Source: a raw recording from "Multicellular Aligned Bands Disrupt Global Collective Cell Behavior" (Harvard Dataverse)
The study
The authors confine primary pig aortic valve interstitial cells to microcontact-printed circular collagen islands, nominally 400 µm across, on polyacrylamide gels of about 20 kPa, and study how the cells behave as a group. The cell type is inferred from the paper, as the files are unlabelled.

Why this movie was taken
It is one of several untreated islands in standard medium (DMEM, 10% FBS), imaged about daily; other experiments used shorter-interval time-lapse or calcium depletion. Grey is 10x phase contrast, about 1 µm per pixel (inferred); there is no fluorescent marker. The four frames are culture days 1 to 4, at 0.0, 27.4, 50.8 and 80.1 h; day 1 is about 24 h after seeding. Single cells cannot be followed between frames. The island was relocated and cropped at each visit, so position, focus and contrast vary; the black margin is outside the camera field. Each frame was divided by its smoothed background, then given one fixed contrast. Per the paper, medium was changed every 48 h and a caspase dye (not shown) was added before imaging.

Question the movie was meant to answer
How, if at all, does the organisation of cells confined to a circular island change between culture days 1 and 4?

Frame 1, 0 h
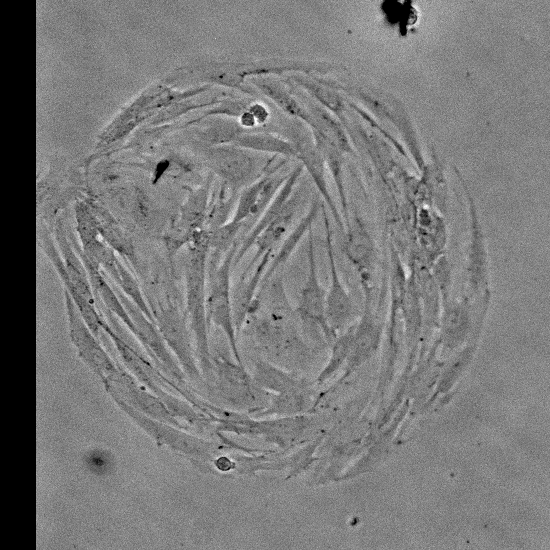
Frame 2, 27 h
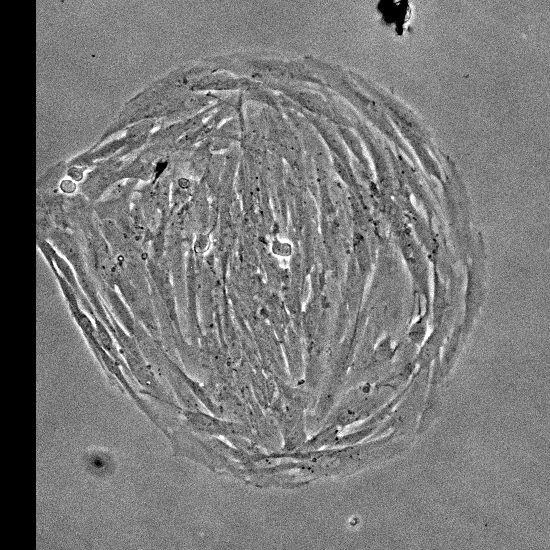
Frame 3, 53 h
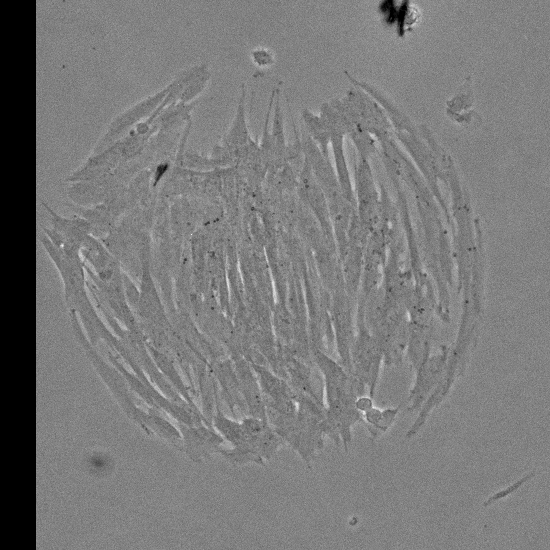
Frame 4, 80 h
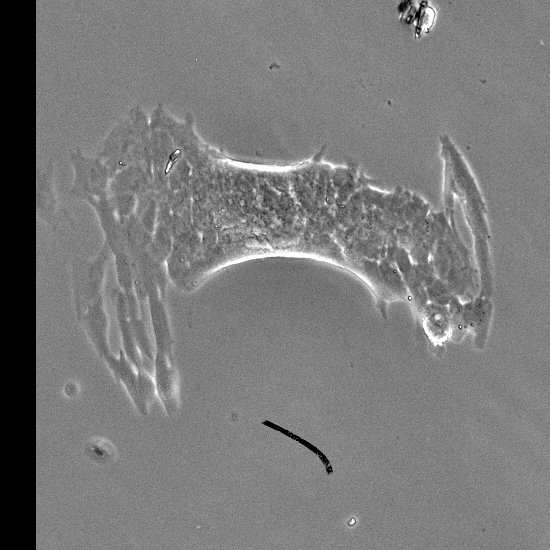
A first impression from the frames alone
Three orientation-mismatch sites all opened, but only the two on the alignment axis went on to collapse. Seen: at 27 h cells of different orientation converge at three places: both poles and the flank corner beside the outgrowth. At 53 h the openings are at these three places. By 80 h both poles have retracted deeply, while the flank side is still covered and has become one end of the bridge, its notch no longer a growing gap. Inference: misalignment may set where the layer first opens, while the angle between the margin and the interior cells decides whether the opening grows. Pull along the cells' long axis would load the polar margins and spare the flank. This refines the notes, which treat mismatch as the main cue. Local adhesion differences could explain it equally well in one island.

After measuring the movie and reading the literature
Aligned cell disc caves in at its poles
In one of four discs of heart-valve cells, the edge opened at three places where cells met at steep angles and only the two in line with the cells caved in, but just one site in one disc separates the proposed causes, so the rule behind it is untested.

The tests that would support the reader's rule came out against it or could not be run. Across four islands, orientation mismatch does not predict where the edge first opens once closeness to the alignment axis is removed (partial 0.09-0.13, p 0.16-0.25), and closeness to the axis does not significantly predict later growth (p 0.09; without island 25-1, p 0.17-0.34). No other island has an off-axis mismatch site, and there are no force or adhesion data.

What is seen, in 1 of 4 islands, is clear. By day 2 the cells of 25-1 ran straight across the disc at 97 degrees, order 0.86. A straight interior inside a curved rim must clash with it at both poles; here a third clash lay beside an off-pattern outgrowth. A map of cell orientation finds just these three mismatch peaks, and the edge lost ground at the same three places by day 3. The flank notch is shallow, about 12-14 pixels in most settings, and partly reflects the outgrowth withdrawing.

By day 4 the top edge had moved from 182 to 118 pixels from the centre and the lower sector had emptied. The flank lost 16 pixels; the adjoining left margin and a left-flank control without mismatch each lost nearly 40. So the flank receded without caving in, and the collapse itself spread 33-57 degrees off axis. These are single frames; projection or averaging is not involved, and contrast or cropping cannot produce a loss this large, though shallow openings on day 3 are near the limit.

The other three islands did not collapse. Of their 13 day-3 openings, five were near strong mismatch, and none grew by more than about 5 pixels on average, including the five within 20 degrees of the axis. Two other near-axis stretches, in 13-2 and 7-1, did deepen by about 25 pixels on day 4. One clear opening in 28-2, away from mismatch and axis, had refilled.

The simplest account is a contractile band whose ends detach, after which the sheet shortens along its length. That cause is inferred. The nearest paper opened shows fibroblast sheets contracting most along their alignment after release; simulated defects can open holes that heal or persist. The source could not be read; its record concerns aligned bands and their traction, and from memory only, its abstract mentions detachment at band ends. Polar collapse is therefore probably known. What is left as new is one flank site in one island.

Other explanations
1. Mismatch adds nothing beyond axis geometry. A straight interior in a tangential rim must clash at the poles; mismatch and angle to axis are correlated at rho -0.69 to -0.88 in 4 of 4 islands. FOR: with axis removed, mismatch has partial 0.09-0.13, p 0.16-0.25, and is negative in 2 of 4 islands. AGAINST: partial 0.51-0.57 in 25-1, where the flank corner 63 deg off axis opened; one site. Probability 0.6 as an account of opening.
2. The flank opening is outgrowth withdrawal. FOR: the layer runs off the disc to the camera border on days 1-2 and ends in separated prongs on day 3. AGAINST: the notch also appears to cut about 25 px inside the fitted circle (estimated by eye). Probability 0.5.
3. The flank survived through outgrowth anchoring or local adhesion. FOR: the outgrowth shows adhesive area outside the print. AGAINST: the right flank, without an outgrowth, also held (214 to 222 px). Probability 0.25.
4. Handling or medium change triggered the final detachment. Not testable in daily frames. Probability 0.2 as a contributor.
5. Imaging or segmentation artefact. Excluded for the polar collapse; possible for shallow openings, for example 7-1 at 220 deg, where a faint margin remains.

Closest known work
Nearest opened: PMC13274700. NIH-3T3 sheets detach from PDMS from the edge and contract most along the director. Same: anisotropic contraction along alignment. Differs: deliberately released sheets, and the passages I read do not test where gaps start. Left as new: only the comparison of an off-axis mismatch site with the poles, n = 1.
PMC13469578 (opened): simulations, motivated by MDCK experiments, in which +1/2 defects generate local strain that opens holes; some heal, some persist. Differs: internal holes in epithelium, not the edge of a spindle-cell disc.
PMC8478414 (opened): confined rat fibroblasts retract to the pattern centre on soft substrates. Differs: not along one axis.
PMC10334361 (source; not openable): aligned bands with traction data, according to its record; probably the same phenomenon.
PMC7614076 (Sonam 2023): tried, not available.

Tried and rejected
Tests the claim needs. (a) Mismatch predicting opening with axis removed: run, came out against across islands (partial 0.09-0.13, p 0.16-0.25), for it only in 25-1. (b) Axis predicting growth: run, not significant (four islands p 0.09; without 25-1 p 0.17-0.34). (c) Growth against mismatch: rho 0.14, p 0.18. (d) Off-axis mismatch sites in other islands: none exist above 30 deg mismatch and 45 deg from the axis. (e) Traction, adhesion, finer timing: not possible with these files.
Against the reading: 8 of 13 day-3 openings in the other islands were away from strong (45 deg) mismatch; the 28-2 one at 150-160 deg (24 px) is real and had refilled by day 4. The 7-1 one at 220 deg is doubtful.
Segmentation at six settings: the collapse holds; the flank notch size does not in one. Searches for the source text found nothing.

